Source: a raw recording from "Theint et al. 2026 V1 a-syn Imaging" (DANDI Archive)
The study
Lewy body dementias involve alpha-synuclein aggregates in cortical neurons and impaired visual perception. Thy1-jRGECO1a mice were injected in primary visual cortex (V1) with alpha-synuclein pre-formed fibrils, which seed aggregates, or a control solution, then imaged awake through a cranial window over the following months. The collection was made to test how the pathology affects spontaneous and visually evoked activity.

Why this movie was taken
It is one of many recordings, not chosen for what it shows. Mouse 408, head-fixed, 4 months after injection (fibrils or control not stated); upper layers of V1, 76 µm deep. Two-photon imaging of jRGECO1a, a red calcium indicator that brightens in neurons and their processes when they fire; aggregates are not reported. Left: fluorescence, fixed contrast. Right: same field, dF/F above each pixel's 30th percentile, black 0% to white +60%; faint flickering grain is photon noise. Pixels 1.1 µm. The clip is a 59.6 s excerpt, 150 frames, about 0.4 s apart, each averaging 4 raw frames, so fast events are blurred. Rigidly aligned; depth motion remains, bleaching uncorrected. By protocol, gratings in one of 8 directions were shown to the opposite eye for 1 s, with 3 s gray between; onsets and directions are not in the file.

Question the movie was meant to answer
Which cells or processes, if any, change fluorescence while gratings are presented, when, and how often?

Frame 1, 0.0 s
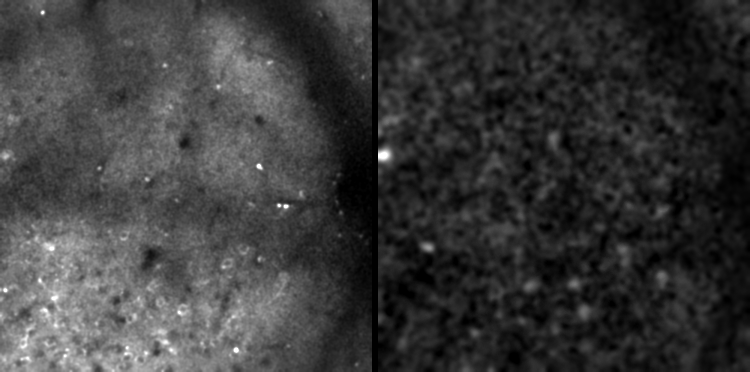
The plane cuts the top of mouse V1, where layer 1, a felt of dendrites and axons with few cell bodies, gives way to layer 2. Excitatory neurons here express jRGECO1a from the Thy1 promoter. When a neuron fires, calcium enters through voltage-gated channels and the indicator brightens within tens of milliseconds; in V1 of such mice it then falls by half in only about 0.11-0.18 s (PMC6181368). In superficial layer 2/3 of healthy V1, about half the neurons respond to gratings (PMC7092962), many preferring certain orientations or directions, so successive gratings should recruit different sparse subsets; the experiment asks whether alpha-synuclein pathology alters that.

Ring-shaped somata, their nuclei largely free of indicator, crowd the lower left, while most of the rest is diffuse neuropil, so the plane probably reaches layer 2 only in part. Blood vessels, which lack indicator, probably make the broad dark band along the right side. The many compact bright puncta may be processes in cross-section or indicator trapped in lysosomes, a known habit of jRGECO1a (PMC4846379); brightness alone does not make them active.

Activity is sparse at this moment. A soma-sized source at the left edge is far above its baseline, a second near the upper border of the cell-rich zone is moderately raised, and a few others are faintly raised, some matching ring-shaped somata. The neuropil sits modestly and evenly above baseline. Whether a grating is on is unknown.

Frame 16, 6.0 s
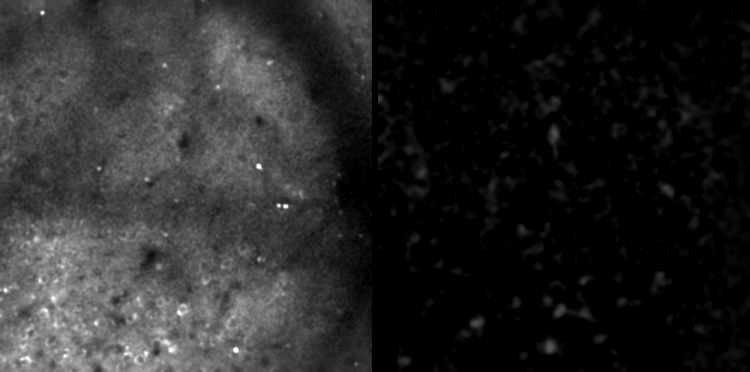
One neuron in the cell-rich zone gives the clearest sign of firing. Its soma brightens strongly at 0.4 s, then again, far above baseline, at 4.0-4.4 s, and has largely faded by 5.2 s. Its ring-shaped outline stays in view throughout, so bursts of spikes followed by calcium clearance explain it well.

Other cells take turns. A scattered group of somata rises at 0.8 s, a partly different group at 2.8-3.2 s, a left-edge soma at 3.6-4.0 s, and at 4.8 s a soma near the right of the zone becomes the strongest source together with a curved process, probably its dendrite. Several sites raised at 0.8 s, this one included, return at 4.8 s. Their outlines show up only as they brighten, while vessels, dark nuclei and steady puncta keep their shapes, so dim resting cells filling with calcium explain this better than a shift in depth. The 4 s gap matches the grating cycle, which makes shared visual drive plausible, though one repeat cannot establish it.

By 6.0 s most somata and neuropil are near or below baseline, probably because synaptic activity has dropped.

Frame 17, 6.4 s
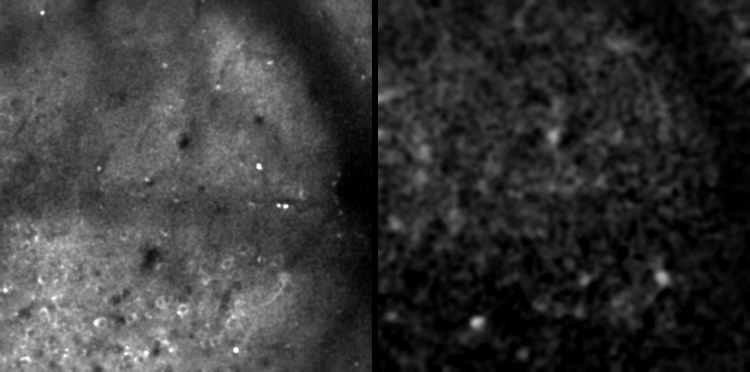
The layer 1-like neuropil moves from about 1% to 9% above baseline within one frame, while the cell-rich zone rises less, to about 4%. Summed calcium in many dendrites and axons could do this, driven by visual input or by arousal. Vessels and dark nuclei keep their shapes and the darkest tissue barely brightens, so neither a depth shift nor stray light from the screen explains it well. One step cannot show that a grating caused it.

Two soma-sized sources stand out against the quiet cell-rich zone. The lower-left one, already faintly raised at 6.0 s, climbs further, making a spike-driven calcium rise plausible. The one near the right of the zone is the neuron with the curved process that was strongest at 4.8 s; its soma is moderately raised again, so it probably fired a second, weaker burst. Two other somata raised at 6.0 s fall back, so the active set is changing rather than the whole population rising.

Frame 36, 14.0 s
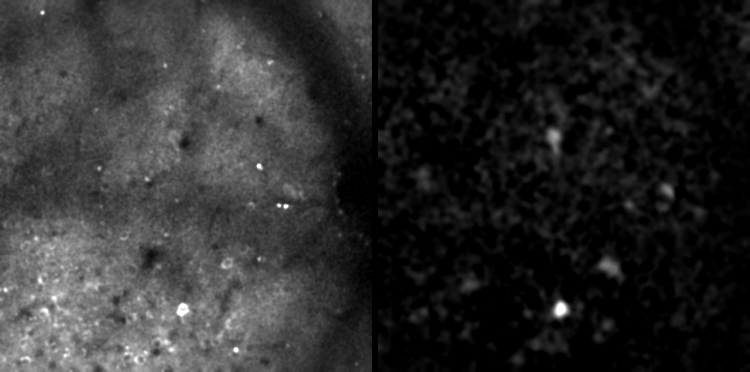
Individual neurons fire at different times over this interval, and one recurs. The ring-shaped soma mid-way across the cell-rich zone, the same cell that peaked at 4.0 s, brightens strongly at 10.0 s, then climbs from barely raised at 12.8 s to far above baseline at 13.2-14.0 s. Its outline is in view beforehand and most of its surroundings stay dark, so repeated bursts of spikes explain this.

Other cells take turns around it. Several somata stand out at 7.6 s. At 8.8 s a soma in this zone and one at the left edge are strongest, joined by the neuron with the curved process and others that were also raised at 0.8 s or 4.8 s; the return of this group after about 4 and 8 s suits the grating cycle. From 10.0 to 11.2 s the strongest sources are a ring-shaped soma toward the upper right of the zone and, from 10.4 s, its left neighbour, both down again by 12.4 s. Sparse recruitment by successive gratings fits this, but spontaneous firing could contribute.

Neuropil rises and falls several times, staying active in the cell-rich zone until 10.8 s and reaching its low at 12.8 s, so synaptic activity is not simply running down.

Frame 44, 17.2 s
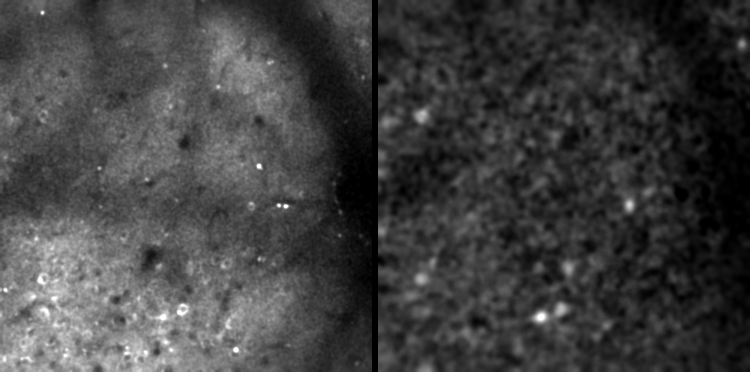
The neuron that fired at 14.0 s fires again at 16.0 s, this time with other cells. Its soma falls steeply by 14.4 s and is near baseline at 15.2 s, as expected when spiking stops and calcium is cleared. It then climbs at 15.6 s and sharply at 16.0 s. A soma at the left of the cell-rich zone rises strongly with it, as does another to its right, and several neighbours rise weakly; most have dropped by 16.8 s. Shared input could synchronise them. The two peaks, 2 s apart, cannot both fall within 1 s gratings separated by 3 s of gray, so at least one is probably spontaneous or a response after grating offset. The later one comes 12 s after this cell's 4.0 s burst, a whole number of grating cycles.

By 17.2 s the strongest source is its immediate left neighbour, with weaker sources in the layer 1-like region.

Neuropil jumps across the field between 15.2 and 15.6 s, dips at 16.4 s and is raised again by 17.2 s, consistent with renewed synaptic activity or arousal.

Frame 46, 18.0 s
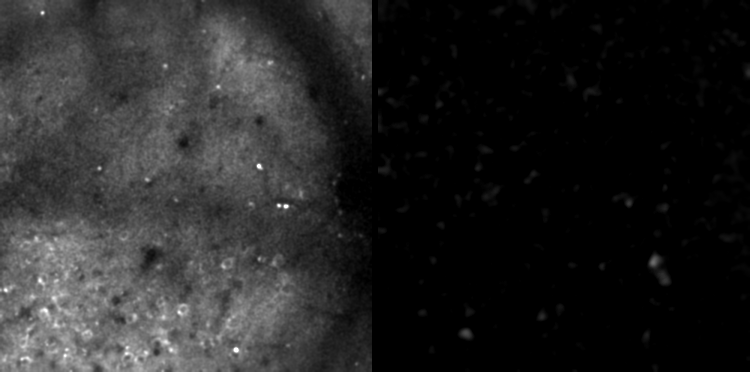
Two neighbouring neurons near the right of the cell-rich zone fire together between 17.2 and 17.6 s. The upper one is a ring-shaped soma with a short process; the lower, about 20 µm away, brightens with the curved, branching process, as expected if spikes open calcium channels in the soma and backpropagate into its dendrite. Both jump far above baseline in one frame while most of the field does not, so shared input to the pair is plausible. Meanwhile, the pair of neighbouring somata that stood out at 17.2 s fades, so the active set changes again.

By 18.0 s nearly all neuropil and somata are at or below baseline, with only the upper neuron modestly raised and the curved process mostly lost. The fall is abrupt and field-wide, but vessels, dark nuclei and bright puncta are unchanged, so a sudden drop in synaptic activity, quickly cleared by this fast indicator, is more likely than a shift in plane. A similar low came at 6.0 s, 12 s or three grating cycles earlier.

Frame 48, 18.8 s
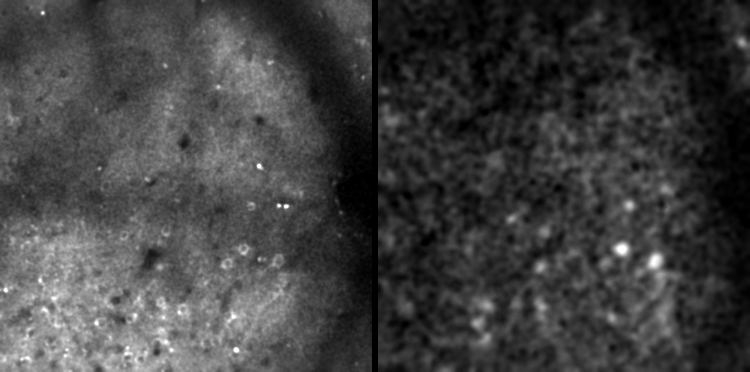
Two neurons near the right of the cell-rich zone become the strongest sources by 18.8 s, and both probably fire. The one further left was among the strongest at 10.0 s; it is hard to see at 18.0 and 18.4 s and its ring appears together with its high dF/F at 18.8 s. The nearby vessels, dark nuclei and puncta do not change in that step, so the ring is better read as a dim resting soma filling with calcium than as a cell moving into focus.

Its neighbour, the upper neuron of the pair that burst at 17.6 s, stays moderately raised through 18.4 s, then climbs again, which points to renewed spikes. The lower neuron of that pair stays weaker, so the two no longer rise equally.

Neuropil rises from its 18.0 s low over both frames, in the layer 1-like region too, probably as synaptic activity resumes.

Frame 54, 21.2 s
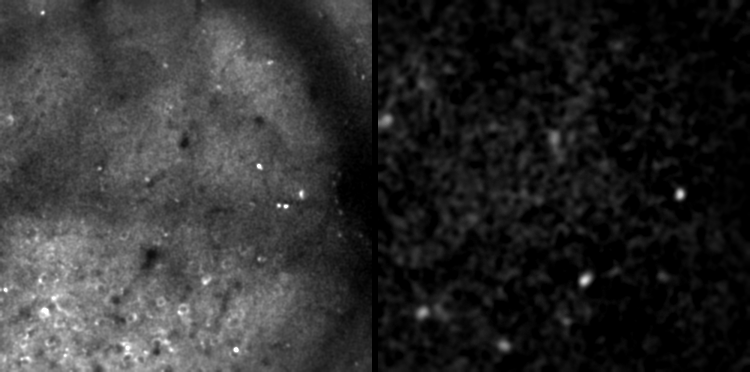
Neurons become active one after another, ending in a shared rise at 20.8 s. A soma at the upper border of the cell-rich zone stands out at 19.6 s and is much weaker by 20.0 s. The ring-shaped soma that fired at 4.0 and 16.0 s then rises from faint at 19.6 s to strong at 20.0 and 20.4 s, and falls away by 21.2 s, its outline in view throughout; this keeps it in step with the 4 s grating cycle, despite its burst at 14.0 s.

At 20.8 s a compact soma in the cell-rich zone, a left-edge soma, the neuron with the curved process, a tapered process beside a small probable vessel in the layer 1-like region and a compact source near the broad vessel are all strong in the same frame. The first four were raised together at 8.8 s too, 12 s or three grating cycles earlier. Such grouped returns suggest shared, probably visual, drive. By 21.2 s the compact soma is still strong, but most of the group and the neuropil have dropped.

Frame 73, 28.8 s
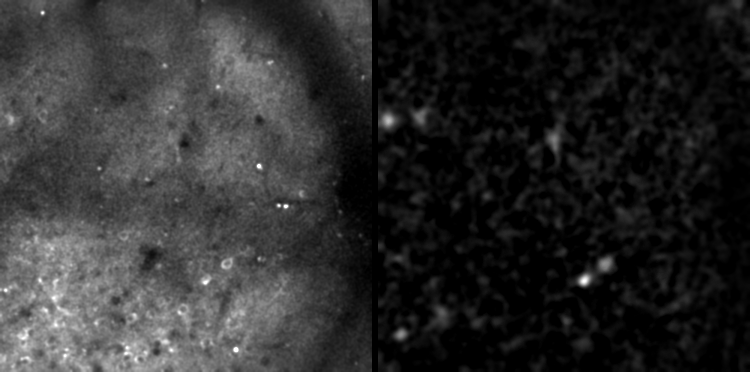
Small, changing sets of neurons remain active, several firing strongly in turn. At 22.4 s only one soma, just above the cell-rich zone, stands out; by 23.6 s almost nothing exceeds neuropil. Then a left-hand soma peaks at 25.2 s and a cell next to the often-active ring-shaped soma at 25.6 s, before the whole field falls silent at 26.0 s.

Firing resumes with a ring-shaped soma toward the upper right of the zone, which is strong from 26.8 to 27.6 s. A second one midway across is moderately raised at 26.4 s, strong at 27.2-27.6 s and near baseline by 28.0 s, its outline in view before and after, so calcium entry and clearance fit. A nearby neuron with a thin process peaks at 27.6 s; its outline fades with its signal, as expected of a cell that is dim at rest.

At 28.8 s the compact soma from 20.8 s, the left-edge source and the tapered process beside the small vessel return together. The 8 s gap equals two grating cycles, and vessels and puncta look no different from earlier frames, so shared visual drive is more likely than refocusing.

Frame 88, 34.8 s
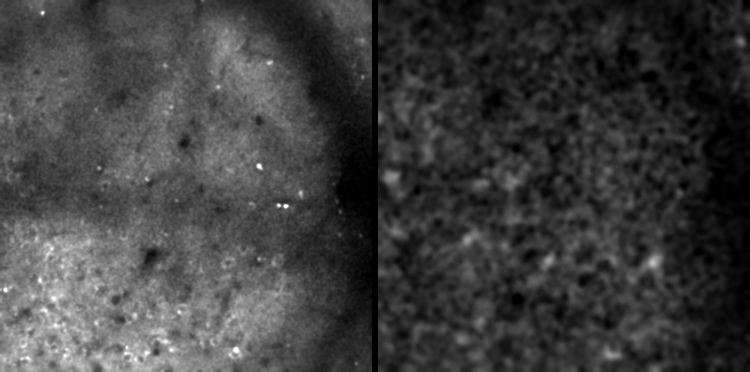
One neuron in the middle of the cell-rich zone probably fires a burst around 32.8 s. Its ring-shaped soma is near baseline at 32.0 s, becomes the strongest source at 32.8 s and is down again by 33.2 s, fast enough for this indicator once spiking stops. Its outline is unclear on either side, as expected of a cell that is dim at rest. At 30.8 s a different soma close by was moderately raised.

The tapered process beside the small vessel and the left-edge source return at 32.8 s, 4 s after their last appearance, though the compact soma that joined them at 28.8 s stays weak. Partners in this recurring group therefore vary from cycle to cycle.

Neuropil is low from 29.2 to 30.8 s, climbs to a peak at 32.8 s, collapses from 33.2 to 34.0 s and is raised again at 34.4-34.8 s. The lows at 18.0, 26.0 and 34.0 s are 8 s apart, a whole number of grating cycles, so field-wide synaptic activity may be following the stimulus. At 34.8 s no soma is strongly active.

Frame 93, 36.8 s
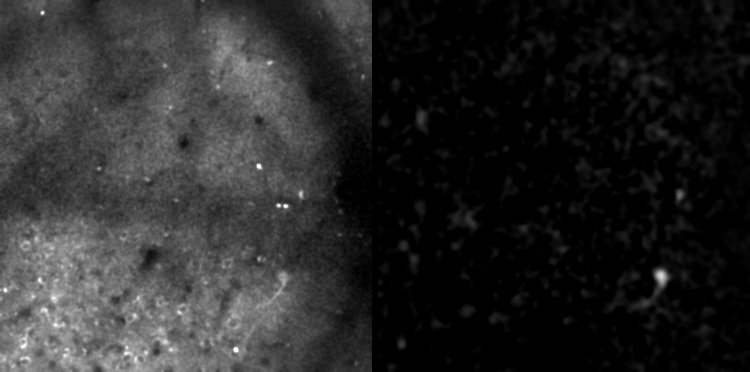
The neuron with the curved process probably carries a sustained calcium rise while the tissue around it goes quiet. Its soma and process are absent at 35.6 s, appear together at 36.0 s, and remain strong through 36.8 s as neuropil falls almost to zero dF/F. Repeated spikes backpropagating into a dendrite could do this. Vessels, dark nuclei and puncta keep their shapes, so neither the onset nor the neuropil fall needs a change of plane. The onset comes a whole number of grating cycles after this neuron's 20.8 s and 4.8 s bursts, give or take a second, so a visual trigger is plausible.

At 34.8 s its ring-shaped upper neighbour was raised alone; now the lower neuron is active alone, so the two cells are not simply tied together.

A compact soma toward the left of the cell-rich zone stands out only at 36.4 s; loss within a frame fits the fast decay of this indicator after a brief burst. A compact source near the broad vessel stays raised from 35.2 to 36.4 s, longer than one 1 s grating.

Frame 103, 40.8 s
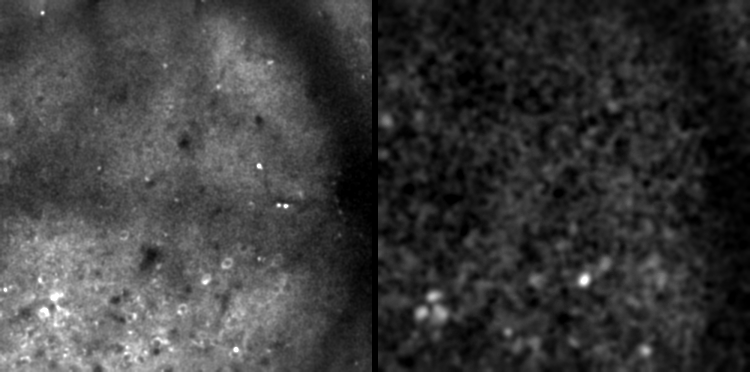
A local group of neurons probably fires together by 40.8 s. Three adjoining somata in the lower left of the cell-rich zone, weak or absent at 40.0 s, brighten over the next two frames, the leftmost already strong at 40.4 s, while most other somata stay near neuropil level. Shared input could recruit such neighbours, whether a grating drove it or not. A compact soma midway across the zone becomes the strongest source at 40.8 s; it is the cell that peaked at 8.8, 20.8 and 28.8 s, so its strong rises keep falling on multiples of the 4 s grating cycle.

Its ring-shaped neighbour is moderately raised at 38.8 s, strong at 39.6 s and weaker at 40.0 s, with its outline in view throughout, as expected for calcium entry and clearance.

The neuron with the curved process is near baseline by 37.6 s, strong with its process at 38.8 s and fading by 39.6 s. Soma and dendrite brighten and dim together while surrounding anatomy is unchanged, so a second burst is the simplest reading.

Neuropil, nearly silent at 38.0-38.4 s, is raised field-wide from 39.2 s, consistent with renewed synaptic activity or arousal.

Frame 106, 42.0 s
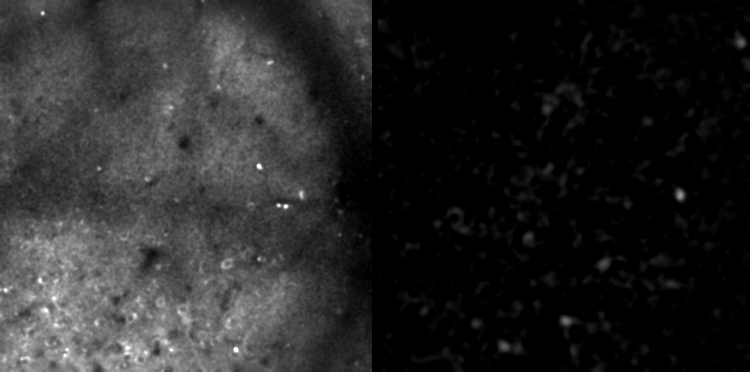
Neurons reach their peaks one after another here rather than together. A ring-shaped soma in the layer 1-like region jumps far above baseline at 41.2 s, is moderate at 41.6 s and nearly gone by 42.0 s. That fits a burst and calcium clearance in a cell that is dim at rest.

In the lower-left trio, the leftmost soma climbs further at 41.2 s while the upper one fades, so their responses were not equal. Midway across the zone, the compact soma is still strong at 41.2 s and loses both signal and outline by 41.6 s, as a dim soma would once its calcium is cleared. Its ring-shaped neighbour, in view throughout, rises from weak to strong at 41.6 s and drops by 42.0 s, so it probably fired. It is probably the cell that peaked at 39.6 s, and both peaks cannot fall within 1 s gratings.

At 42.0 s neuropil collapses field-wide while vessels, dark nuclei and bright puncta stay as they were, so falling synaptic activity explains it better than a shift in depth. Like the lows at 26.0 and 34.0 s, this one comes a whole number of 4 s cycles after the 18.0 s low.

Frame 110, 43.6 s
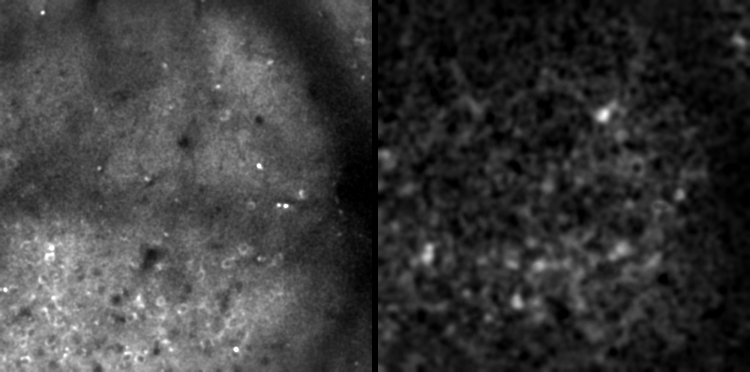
One ring-shaped soma midway across the cell-rich zone probably fires while its surroundings are quiet. It is near baseline at 42.0 s, strong at 42.4 s and stays at about that level through 43.2 s. Its outline stays in view and neuropil is at its lowest at the onset, so calcium entry fits well, with spiking continuing for most of a second.

Activity then spreads to other cells. A soma to its right with side processes dominates at 42.8 s and is about half as strong by 43.2 s; soma and processes brightening together suggest a burst that reaches its dendrites. Toward the upper right of the zone, the ring-shaped soma that was strong at 18.8 and 27.2 s peaks at 43.2 s with a short process, then drops while still outlined, so it probably fired again. The cell to the left of the first, teardrop-shaped, rises with it at 43.2-43.6 s, and in the layer 1-like region another soma climbs from 42.8 to 43.6 s.

Neuropil recovers field-wide over about 1.2 s, consistent with returning synaptic drive or arousal. A pair at the left is abruptly bright by 43.6 s.

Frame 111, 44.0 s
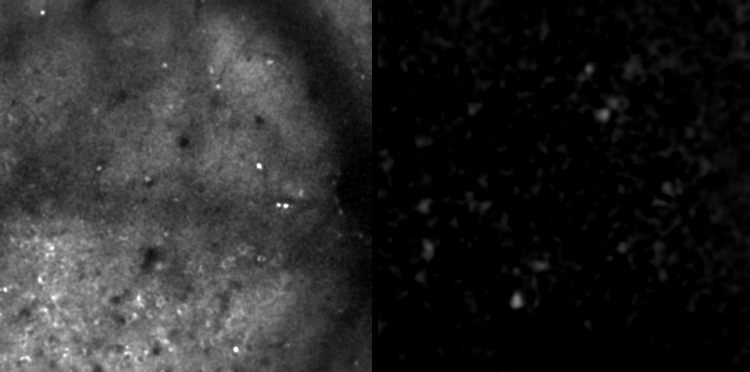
Most of the tissue falls quiet in a single 0.4 s step. Neuropil drops field-wide to near baseline, undoing the recovery that had taken about 1.2 s, and somata in the layer 1-like region and the lower left dim with it. Vessels, dark nuclei and bright puncta look the same in both frames, so a brief drop in synaptic activity, cleared quickly by a fast indicator, fits better than a shift in depth; a small shift cannot be excluded. Coming 2 s after the 42.0 s collapse, this fall is out of step with the lows that recur on the 4 s grating cycle.

A compact, teardrop-shaped soma in the cell-rich zone remains the strongest source. It stays visible in fluorescence and weakens from about 37% to 24% dF/F, so residual calcium or continued firing is plausible. The layer 1-like soma that had climbed until 43.6 s falls from about 50% to 20% as calcium is cleared. The left-hand pair fades just as abruptly as it appeared, consistent with a brief burst.

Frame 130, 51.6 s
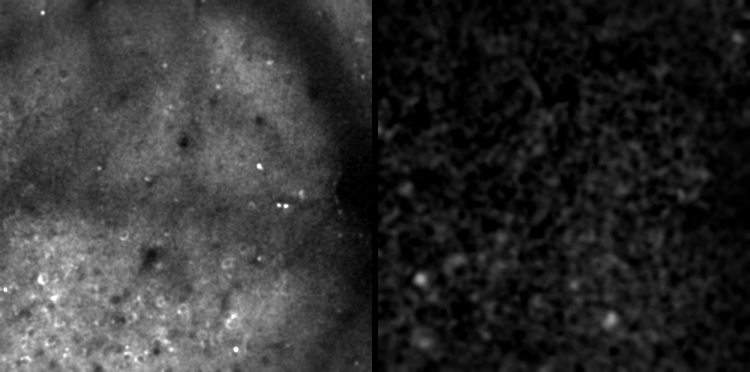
The cortex goes from near silence to renewed sparse firing. At 44.8 s the neuron with the curved process, the compact soma and the teardrop-shaped soma rise together once more, 4 s after the compact soma's 40.8 s burst; all are weak by 45.6 s, and from 46.0 to 46.8 s almost nothing exceeds baseline. Neuropil is raised again by 48.0 s, so bleaching is not the sole cause, and vessels and puncta are unchanged, so low synaptic drive is the likely one.

The strongest firing comes at 47.6 s, in a ring-shaped soma midway across the zone and a branched cell farther right; both fade by 48.4 s. At 48.0 s the teardrop-shaped soma, the curved-process neuron and, moderately, the ring-shaped soma that burst at 14.0 and 16.0 s follow; two of these are raised again at 49.2 s and near baseline by 50.0 s. Shared input could link them.

Activity then moves on: a soma at the zone's upper border peaks at 50.4 s and fades by 51.6 s while still outlined. By then the strongest sources are one at the left and the branched cell of 47.6 s, whose return after about 4 s suits the grating cycle.

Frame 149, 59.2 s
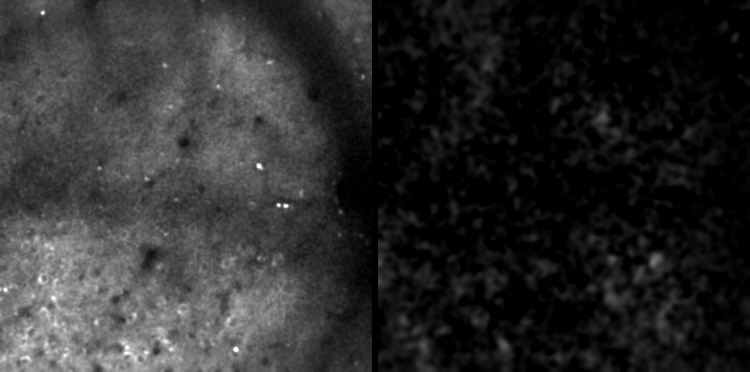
Small, changing sets of neurons stay active. The compact soma leads a group at 52.8-53.2 s, 8 s after its 44.8 s rise, again with the left-edge source. The field then falls silent at 53.6 s. The best evidence for firing follows in the ring-shaped soma toward the upper right of the cell-rich zone, which becomes the strongest source at 54.4 s and, after a dip, again at 55.6 s, fading by 56.4 s; a second ring-shaped soma midway across rises with it. At 56.0 s the soma that burst at 14.0 and 16.0 s is moderately raised.

The compact source near the broad vessel is raised at 54.0, 55.2 and 56.8 s. At 58.0 s its signal is weaker and spread along a thin strip beside it, while the adjacent puncta and vessel edge are unchanged, so the change is local to this structure rather than a shift of the whole plane.

Neuropil is near zero from 57.2 to 58.8 s, with only weak somatic sources, and has partly recovered by 59.2 s. Over the minute, firing looks sparse but not random in time: groups of cells and the field-wide lows return at multiples of the 4 s grating cycle.

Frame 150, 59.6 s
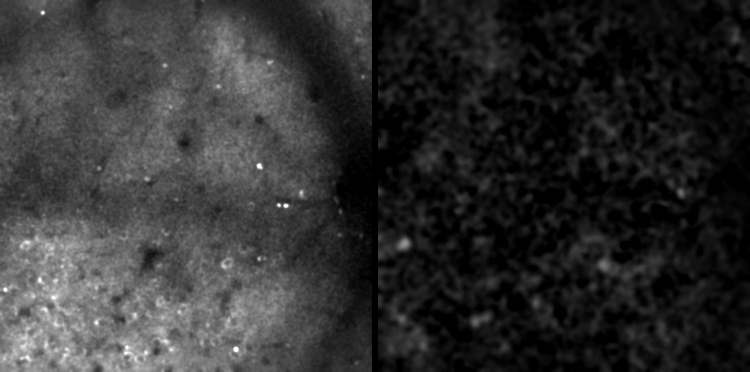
One neuron near the left, at the upper border of the cell-rich zone, goes from neuropil level to the strongest source within 0.4 s, probably with a burst of spikes. Its outline becomes clear in fluorescence in the same step, as expected of a dim resting soma that fills with calcium. A ring-shaped soma toward the right of the zone also rises moderately, while the neighbour that was strongest at 59.2 s fades. Vessels, dark nuclei and bright puncta are the same in both frames, so this exchange of cells reads as a change in who is active rather than in depth. The clip ends before calcium clearance could confirm it.

Weaker sources rise lower in the zone, and the compact source near the broad vessel partly returns. Neuropil rises a little but stays low, with no coordinated surge. The last frame comes just before the next multiple of 4 s, when earlier cycles usually showed activity picking up, but one frame cannot show that a grating drove it.

